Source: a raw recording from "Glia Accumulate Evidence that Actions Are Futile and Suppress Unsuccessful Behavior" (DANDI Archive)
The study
Paralysed larval zebrafish swim fictively in virtual reality; tail electrodes record swim commands while a forward-drifting grating prompts swimming. In closed loop each swim moves the grating backward; in open loop this feedback is withheld. The authors image calcium in neurons, radial astrocytes or both to ask how the brain detects failing actions and switches between active and passive behaviour.

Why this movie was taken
It is one of many whole-brain recordings, not chosen for what it shows. Larva 20170113-3, 7 days old, GCaMP6f in neurons (brighter when calcium rises). Light-sheet view from above, forebrain left, hindbrain right. Left panel: fluorescence. Right panel: dF/F against each pixel's 20th percentile in this clip, black 0 to white +148%. Mean of 4 mid-depth planes of 29, so depth is merged; pixels binned 4x4; no motion or bleaching correction; scale not recorded. 150 volumes, about 0.37 s apart, 0 to 54.59 s, excerpted around a randomly chosen stop in swimming. Open loop throughout; grating drifts forward almost continuously, at 1.5x speed at 12.7-13.0 and 49.3-49.6 s. Swim bouts: 10 at 0.5-12.4 s (strongest 7.8 s), 7 at 18.5-24.4 s; none detected at 12.4-18.5 or 24.4-54.6 s.

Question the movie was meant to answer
Does neuronal calcium differ between periods with and without swim attempts when feedback is withheld, and if so where and when?

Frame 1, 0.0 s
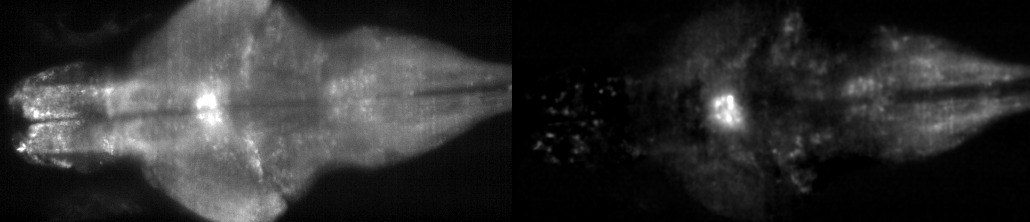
The larva's brain turns visual motion into swimming. In larval zebrafish generally, retinal signals reach the pretectum and tectum, and midbrain and hindbrain premotor neurons, including reticulospinal cells, then drive the spinal circuits for swimming. Forward drift normally evokes swims that cancel the drift. Here the paralysed fish still issues motor commands, but open loop withholds that result, so every attempt fails. The recording asks which neurons differ between trying and pausing. GCaMP6f reports neurons only, so any astrocyte contribution can only be inferred.

The brain is already active just before the clip's first bout at 0.5 s. Calcium stands furthest above its low level in a compact midline cluster between the front parts of the tectal lobes, probably midbrain or caudal diencephalon, though merged depth prevents naming a nucleus. Neurons and neuropil along both sides of the hindbrain are moderately raised, as are patches at the lateral midbrain–hindbrain border, while the tectum is only weakly raised and the forebrain shows scattered active spots. The hindbrain pattern fits a motor network still carrying calcium from swims before the clip or preparing the next one, but visual drive could also contribute. Bleaching would inflate early dF/F, but alone would not readily explain such focal peaks.

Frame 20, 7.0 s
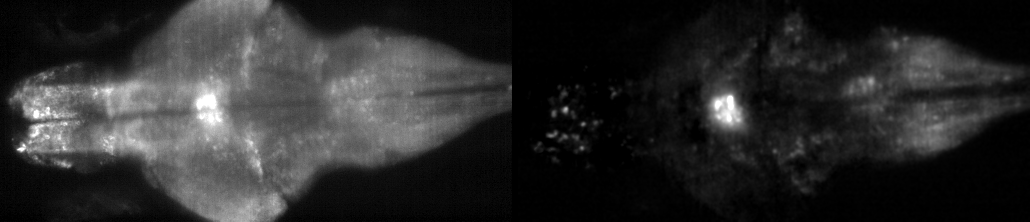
The larva keeps issuing swim commands that go unanswered, and its hindbrain stays active on both sides in waves. Caudal hindbrain calcium dips just after the start, lifts near 1.5 s, climbs to its highest level of this interval at 4.0–4.4 s, then falls back by 5.1 s and changes little to 7.0 s, before the strongest bout. The large rise follows the vigorous bout at 2.9 s by about a second. This fits premotor neurons and neuropil recruited bout by bout, with GCaMP6f smearing closely spaced bouts into a raised, rippling baseline; individual bouts cannot be matched at this sampling. One small spot, probably a neuron or small cell group, lights up on one side at 4.8 s and stays on.

The midline cluster stays strongly raised but ripples too, mostly in step with the medial and far caudal hindbrain, so it is not independent of the motor signal. Between 6.2 and 7.0 s, after the bout at 6.0 s, it climbs again while most of the hindbrain does not. It probably combines bout-related input with a slower visual or state-related signal, which only the coming pause can begin to separate.

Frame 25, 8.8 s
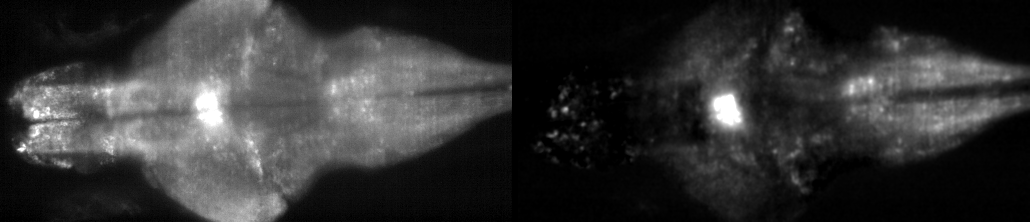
The strongest bout, at 7.8 s, is followed by a broad recruitment of the hindbrain. Calcium changes little overall up to the bout, begins to climb in medial and far caudal neuropil on both sides by 8.1–8.4 s, and jumps by 8.8 s there, in scattered probable cell bodies and in the rostral cluster beside the midline; the lateral flanks lag. This fits premotor and reticulospinal circuits driven hard by a vigorous attempt. Yet the steepest rise comes about a second after bout onset, late for GCaMP6f alone, so continued firing, a further bout or activity set off by the failed attempt may contribute.

The midline cluster is high by 8.8 s, but it has been climbing since about 6.6 s, before this bout. It may be adding up input from successive attempts, including the vigorous one at 6.0 s, or reporting rising arousal; neither can be told apart here. The tectum also roughly doubles its small signal from 7.0 to 8.8 s, although open loop adds no swim-driven visual motion, suggesting a wider arousal or motor-related signal. The lateral edges of the rostral hindbrain flicker down as the rest rises; slight tissue displacement could do that, but hardly the widespread rise.

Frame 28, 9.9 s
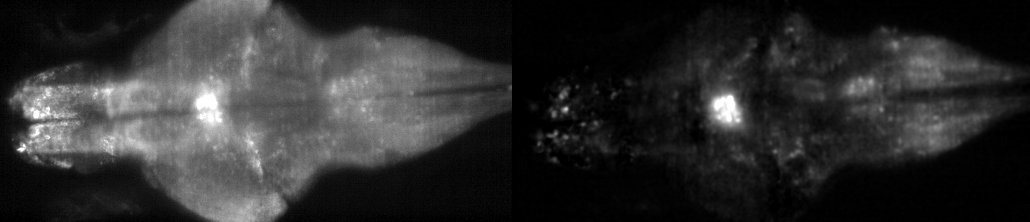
The hindbrain's burst of activity ends quickly: calcium peaks on both sides around 9.2 s, then falls clearly by 9.5 s and further by 9.9 s. A drop this fast is close to GCaMP6f's own decay, so the recruited premotor neurons probably cut their firing sharply soon after the peak, leaving calcium to be pumped and buffered away. The fish is still within its swimming period, so this marks a lull between attempts rather than the later stop.

The fall is uneven. Medial and far caudal neuropil fades most, while the lateral flanks fill in at 9.2 s and then hold up better, and the small rostral cluster beside the midline stays raised. Slower or longer-firing cells could explain this, though tissue settling back could produce the lateral part.

The midline midbrain cluster dims modestly, resolving into separate bright spots, and the tectum sinks back too. Their shared rise and fall strengthens the idea of a brain-wide arousal or motor-related signal riding on the cluster's sustained activity. Forebrain spots persist without following it clearly.

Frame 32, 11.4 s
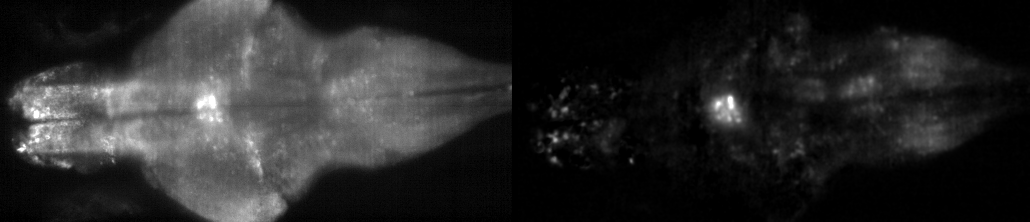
The hindbrain's swim-related activity keeps running down, now more gradually than in the sharp fall after 9.2 s. Caudal neuropil holds or slightly brightens along both flanks at 10.3 s, drops by 10.6 s, levels off and is lower still at 11.4 s. The stepwise fall suggests that some premotor firing, perhaps from a weak attempt, briefly slows calcium clearance, although slight displacement could contribute to the flank change at 10.3 s.

The midline midbrain cluster also loses calcium, its merged bright core shrinking to a few separate spots by 11.4 s. A few neurons or small cell groups therefore seem to sustain the signal while their neighbours quieten. The cluster is already dimming at 10.3 s while the hindbrain flanks hold, so the two do not share one simple time course.

The rostral hindbrain cluster beside the midline fades less than the caudal neuropil, and forebrain spots persist. Because swimming continues until 12.4 s, this decline starts before the pause; whether it foreshadows giving up or is just recovery from the burst is still open.

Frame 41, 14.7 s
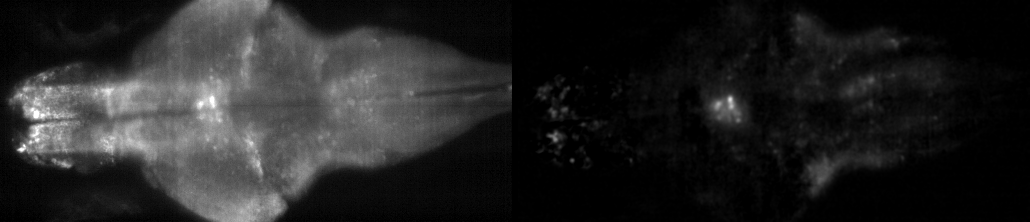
The hindbrain makes one last recruitment before the larva stops swimming. By 12.5 s calcium brightens, mainly along both caudal flanks and in the rostral midline-adjacent cluster, matching the final swim activity. This suggests that the earlier decline was recovery between attempts, since the motor network could still re-engage. By 13.2 s the caudal neuropil has dimmed sharply, and by 14.7 s little signal remains there, so premotor drive has probably ceased and calcium is being cleared. The rostral cluster fades more slowly, and a small spot across the midline briefly outlasts the neuropil.

The midline midbrain cluster does not rise with this last recruitment. It then decays steadily with a time constant near 5 s, against about 1 s for the caudal hindbrain. Firing that tapers off after the attempts, or unusually slow calcium clearance, could both produce this, so its lingering signal does not prove a drive separate from swimming. Forebrain spots also persist.

As the motor signal collapses, the lateral edges of the rostral hindbrain brighten, most clearly on one side. These could be neurons engaged by passivity or by the brief visual speed-up, but faint signal precedes the stop and tissue displacement could contribute at these edges. The tectum shows no clear response to the speed-up.

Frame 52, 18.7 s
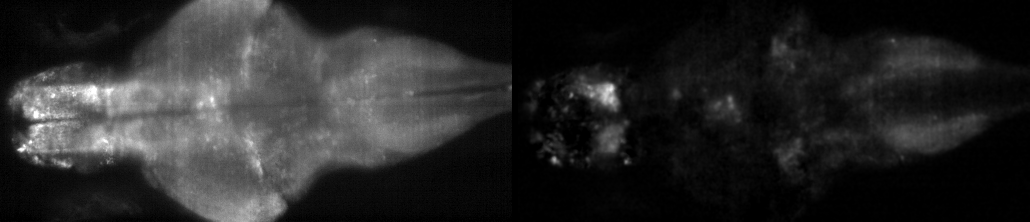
The larva's brain leaves its pause in stages, with the forebrain stirring before the motor network. Until about 16.9 s the caudal hindbrain stays quiet and the midline midbrain cluster keeps losing calcium, despite the continuing drift. Diffuse signal then appears in the caudal forebrain by 17.2 s, jumps on both sides by 17.6 s, more so on one, and is still building at 18.7 s. It is probably telencephalic neuropil, though merged depth does not exclude the habenula. This precedes the first new bout at 18.5 s, so it cannot be a consequence of that bout; it may reflect arousal or a change of state, but one instance cannot show that it triggers swimming.

The caudal hindbrain flanks lift faintly by 18.0 s, perhaps in preparation, then brighten clearly by 18.7 s with patches near the midbrain–hindbrain border, fitting renewed premotor recruitment. The midline cluster does not rebound.

The lateral rostral hindbrain edges fade from 15 s, brighten again on both sides at 17.2–17.6 s together with the forebrain, then lose more than half of that signal by 18.7 s as the motor signal rises. Pause-linked neurons that fall silent as swimming returns would fit, but so would tissue displacement around the swim.

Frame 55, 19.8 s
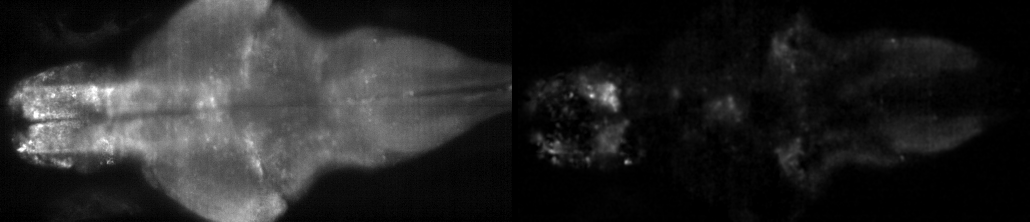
The first attempt of the new swimming period recruits the caudal hindbrain only briefly. Calcium is already falling on both sides by 19.1 s, then declines more slowly to 19.8 s, as expected if premotor neurons fire a short burst around the 18.5 s bout and GCaMP6f then decays. One flank holds more signal throughout, so recruitment or clearance is probably uneven, while a few small spots, probably cells, outlast the neuropil.

The patches near the midbrain–hindbrain border barely fade, so their neurons are not simply copying the caudal motor signal. The caudal forebrain dims slightly but stays active, consistent with a state outlasting one bout. The midline midbrain cluster still shows no rebound.

The lateral rostral hindbrain edge, clearest on one side, returns faintly from 19.1 s as motor signal falls. Because this happens within the swimming period, it weakens my idea of pause-linked neurons; between-bout activity or swim-related tissue displacement now seems more likely.

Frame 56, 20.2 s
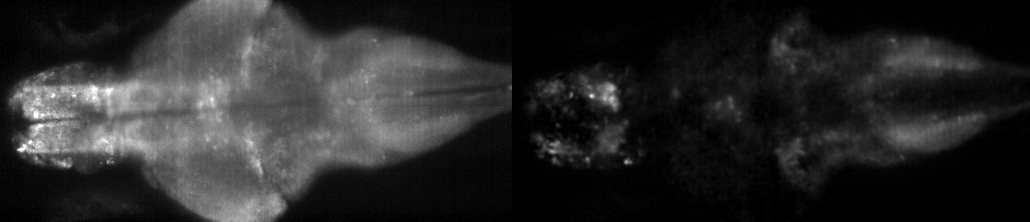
The larva re-engages its swim network: calcium rises along both caudal hindbrain flanks within a single volume, ending the decay that followed the 18.5 s bout. Onset this fast fits GCaMP6f reporting a fresh burst of premotor firing, most likely with the next swim attempt, although individual bout times are not given here. Small bright spots, probably cells, keep their positions across the interval, so tissue displacement cannot readily explain the increase.

The strongest signal is diffuse, suggesting that neuropil dominates, with a few probable cell bodies appearing within it or along its medial border. Both sides join in, as expected for a swim command, but one flank again carries more signal. A lateral spot that outlasted the previous decay barely changes, so its activity is not simply tied to this recruitment.

The midline midbrain cluster scarcely changes, while the caudal forebrain and midbrain–hindbrain border patches stay active and the rostral forebrain brightens. A strong recruitment of the flanks therefore neither requires nor restores the cluster's earlier high activity.

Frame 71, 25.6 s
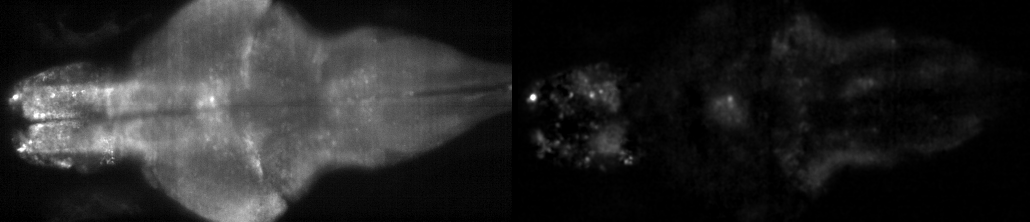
The larva enters its second pause after a swimming period whose later attempts recruit the motor network only weakly. The calcium rise at 20.2 s collapses on both caudal hindbrain flanks by 21.2 s. Only small lifts follow, at 21.6, 23.1 and 24.5 s, before little remains at 25.6 s. Premotor neurons probably fired short, weak bursts for the later attempts, then quietened after the last bout by 24.4 s.

The midline midbrain cluster does rebound, in steps that coincide with these three lifts: it doubles between 21.2 and 24.5 s, then loses about a third by 25.6 s. It ignored the larger flank recruitments at 18.7 and 20.2 s. Its steps follow the medial and far caudal hindbrain rather than the flanks, so it may belong to one kind of attempt and add up over several of them, both guesses. A small rostral hindbrain group beside the midline, on one side, follows a similar course.

The rostral forebrain flares around 20.5–20.9 s and fades by 22 s. Caudal forebrain signal rebounds near 23 s, so it does not rise only before swimming resumes; midbrain–hindbrain border signal fades gradually. One probable neuron or small cell group at the forebrain's rostral tip, perhaps in the olfactory bulb, switches on at 25.3 s and is brighter at 25.6 s; any link to stopping is unknown.

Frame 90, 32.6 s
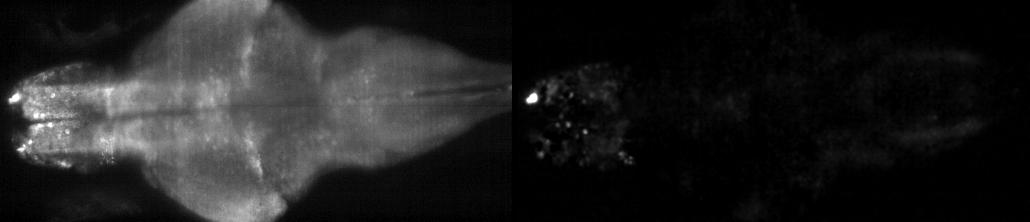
The larva settles into a quieter brain state as its pause lengthens, although the grating still drifts. The midline midbrain cluster keeps losing calcium and is nearly at its low level by 32.6 s. Its time constant of about 4–5 s resembles its decay in the first pause and seems slow for GCaMP6f alone, so its neurons probably reduce firing progressively. It was still modestly raised just after swimming stopped, which fits a slow state or a leaky memory of recent attempts better than steady visual drive. Midbrain–hindbrain border signal fades too.

Caudal forebrain neuropil weakens unevenly, with small rebounds on one side at 26.7 and 29.3 s, while a few probable cells nearby brighten. The rostral-tip cell or group intensifies by 26.7 s and stays on, so it is sustained rather than a brief flare.

The caudal hindbrain lifts faintly on both sides at 26.7 s and again at 32.2 s, within a single volume and without detected swims; the second lift is already easing at 32.6 s. This is possibly subthreshold motor drive, a missed weak bout or slight displacement, since the rostral hindbrain edges dim at the same moment. No broad pause-active hindbrain population appears, though merged depth could hide a small one.

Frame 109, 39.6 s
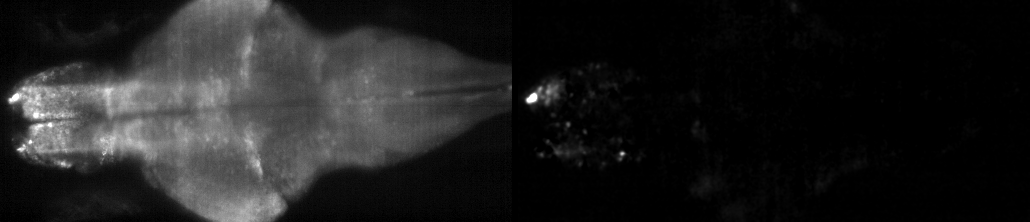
The larva is deep in its passive state: its motor network falls back to its low calcium level although the grating still drifts, so visual drive alone does not sustain that activity. The faint caudal hindbrain lift seen at 32.6 s is gone within about a second; a second one rises on both flanks at 33.7–34.1 s and is gone by 35.5 s. No detected bout accompanies either, so any premotor drive behind them stayed below swim threshold or produced attempts too weak to detect. The midline midbrain cluster also sinks to its low level, which argues against a continuous signal of the unanswered drift, though low dF/F does not mean silent neurons.

Forebrain activity instead shifts forward. Diffuse caudal neuropil signal dissolves by 35.9 s, while tissue just behind the rostral-tip cell or group waxes and wanes, then broadens by 39.6 s. This probably involves olfactory bulb neurons and neuropil, perhaps spontaneous or odour-driven. One caudolateral cell brightens from 37.4 s as medial cells slowly dim. Such scattered, one-sided activity looks more like local circuits than a shared pause signal.

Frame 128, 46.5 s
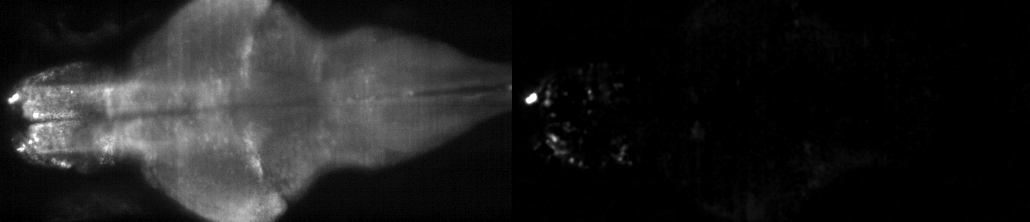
The larva stays passive, with its motor network almost silent and its remaining activity mostly in small forebrain groups. Both caudal hindbrain flanks lift briefly at 40.3 s and more weakly at 43.2 s, each for about a volume or two and with no bout detected, like the lift at 32.2 s but smaller. Any premotor drive again probably stayed below swim threshold, or the attempts were too weak to detect. The midline midbrain cluster does not recover, which further weakens the idea that it continuously signals the drift.

The rostral-tip cell or group stays bright while the diffuse signal behind it fades by 43.2 s, leaving a few probable cells. On the opposite side, diffuse rostral signal condenses into a small cluster that strengthens through 46.5 s. Shared input to olfactory bulb neuropil may be subsiding while a few neurons keep firing. The caudolateral cell dims as its neighbours persist.

Both tectal lobes brighten faintly with the lift at 40.3 s, and one then shows a compact diffuse patch from 40.7 s that fades over about a second. The tectum is spontaneously active in other larvae (PMC6021757); here the coincidence with the flank lift leaves open a shared arousal or motor-related input.

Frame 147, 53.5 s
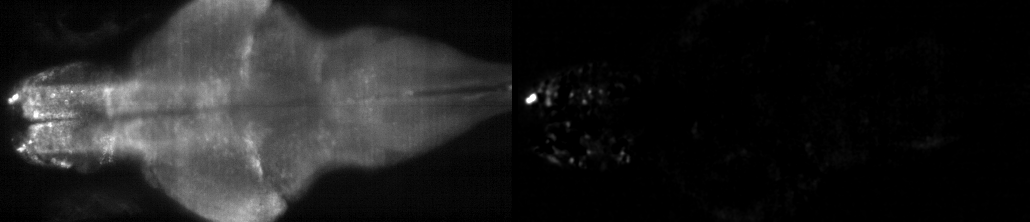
The larva remains passive to almost the end of the clip, and its motor network stays near its low calcium level. The brief grating speed-up at 49.3–49.6 s evokes no clear tectal or hindbrain response; a faint spot near the rostral hindbrain midline is already present from 48.0 s. Both caudal flanks lift faintly for about one volume at 46.9 s and again at 53.1 s without a detected bout; the weak streak on one flank at 53.5 s is what remains of the second. These repeat the earlier two-sided lifts and could again be weak motor drive, although the rostral hindbrain edges dim as the flanks brighten at 53.1 s, so displacement is not excluded.

Forebrain groups turn over independently of swimming. The rostral-tip cell or group stays bright, while diffuse signal behind it fades by 49.8 s, returns by 51.3 s and broadens at 52.4 s. Lateral signal on the opposite side strengthens over the same seconds, hinting at shared olfactory bulb input, but falls back sooner; the small cluster there fades. A medial probable cell switches on by 48.7 s and persists.

Across this clip, hindbrain calcium is higher around swimming, whereas the midline midbrain cluster outlasts it and then subsides. No broad neuronal population sustains the long pause, though astrocytes are unseen.

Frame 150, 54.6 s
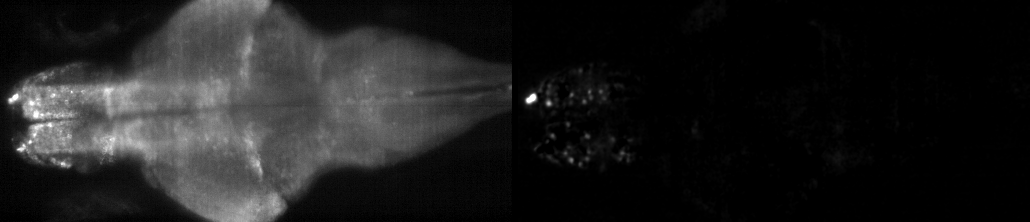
The larva ends the clip still passive, with its motor network near its low calcium level. The streak on one caudal hindbrain flank fades within about a second without a bout. Quick clearance after a weak burst, or tissue settling back, would fit; swim drive does not return. A diffuse patch in the rostral hindbrain on the same side at 54.6 s is too faint and brief to interpret.

Forebrain activity keeps shifting locally. The rostral-tip cell or group stays bright, and the signal behind it changes little overall but gathers into small spots, probably cells; lateral signal on the opposite side stays low. The two sides no longer move together, which leaves my guess of shared olfactory bulb input unsettled. Faint diffuse signal also grows farther back on both sides by 54.2 s, somewhat like the stirring before 18.5 s but much weaker; the clip ends before any consequence could show.

Neurons firing steadily throughout, including visual ones, would be hidden by dF/F, so low signal does not show that drift goes unseen.

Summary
In larval zebrafish, visual motion reaches the pretectum and tectum, and midbrain and hindbrain premotor circuits turn it into swim commands. In this open-loop recording no attempt cancels the drift. The larva still tried repeatedly: hindbrain calcium was raised on both sides from 0 s, surged after the strongest bout (8.8-9.2 s), fell by 11.4 s and rose again at 12.5 s. In the first pause it dropped by 14.7 s. Caudal forebrain signal rose from 17.2 s, before swimming resumed at 18.5 s. Hindbrain recruitment then returned (18.7 and 20.2 s) but weakened before the second stop. The midline midbrain cluster was strong early, rippling with the medial and far caudal hindbrain, decayed over about 5 s in the first pause, rebounded in steps from 21.6 to 24.5 s, and subsided by 32.6 s. During the long pause the hindbrain stayed near its low level apart from brief faint lifts, while small forebrain groups, probably including olfactory bulb neurons, kept changing.

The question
Partly. Neuronal calcium does differ: both hindbrain flanks are higher around swim attempts (8.8, 12.5, 18.7, 20.2 s) and low in pauses (14.7, 39.6, 54.6 s). The fall and return across the first pause argue against bleaching alone, and late drift in hindbrain fluorescence is small. The midline cluster differs more slowly, outlasting swimming at 25.6 s and fading by 32.6 s. I saw no broad neuronal population sustained by pausing. The rostral hindbrain edges brighten as swimming stops at 12.4 s, but they also flicker within swimming and can dim and return between successive volumes, so displacement may explain them. The rostral-tip signal starts near the second stop but has no counterpart in the first. Two pauses in one fish, merged depth, uncorrected movement and a baseline drawn largely from the long pause limit the answer. Without closed loop or astrocyte signal, neither failure detection nor cause can be judged.

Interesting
1. The midline midbrain cluster ignores the strong flank recruitments at 18.7 and 20.2 s, rebounds with the weaker late lifts (21.6, 23.1, 24.5 s) and outlasts swimming. It could hold a slow arousal state or a leaky memory of one kind of attempt. In two other larvae of this dataset, midbrain cells near the midline also rose over open-loop attempts and decayed over several seconds afterwards. I am confident of the time course, but not of its meaning or identity; early peaks exceed the display range. Depth-resolved recording across many bouts, in open and closed loop, then ablation or silencing, would test this.

2. Caudal forebrain signal rises about a second before swimming resumes at 18.5 s. It could mark a state change that favours swimming. Confidence is low: it rebounds near 23 s within swimming, a much weaker rise at 54.2 s has no visible outcome, and no comparable earlier rise preceded resumed open-loop swimming in two other larvae. Aligning many resumptions, then stimulating or silencing the region, would test it.

3. Both caudal hindbrain flanks lift briefly without detected bouts (26.7, 32.2, 34.1, 40.3, 43.2, 46.9, 53.1 s). This could be premotor drive below swim threshold. Confidence is moderate to low, because missed weak bouts or displacement could contribute, and the long pauses of two other larvae showed no such lifts. Motion-corrected imaging with intracellular motor neuron recordings would test it.

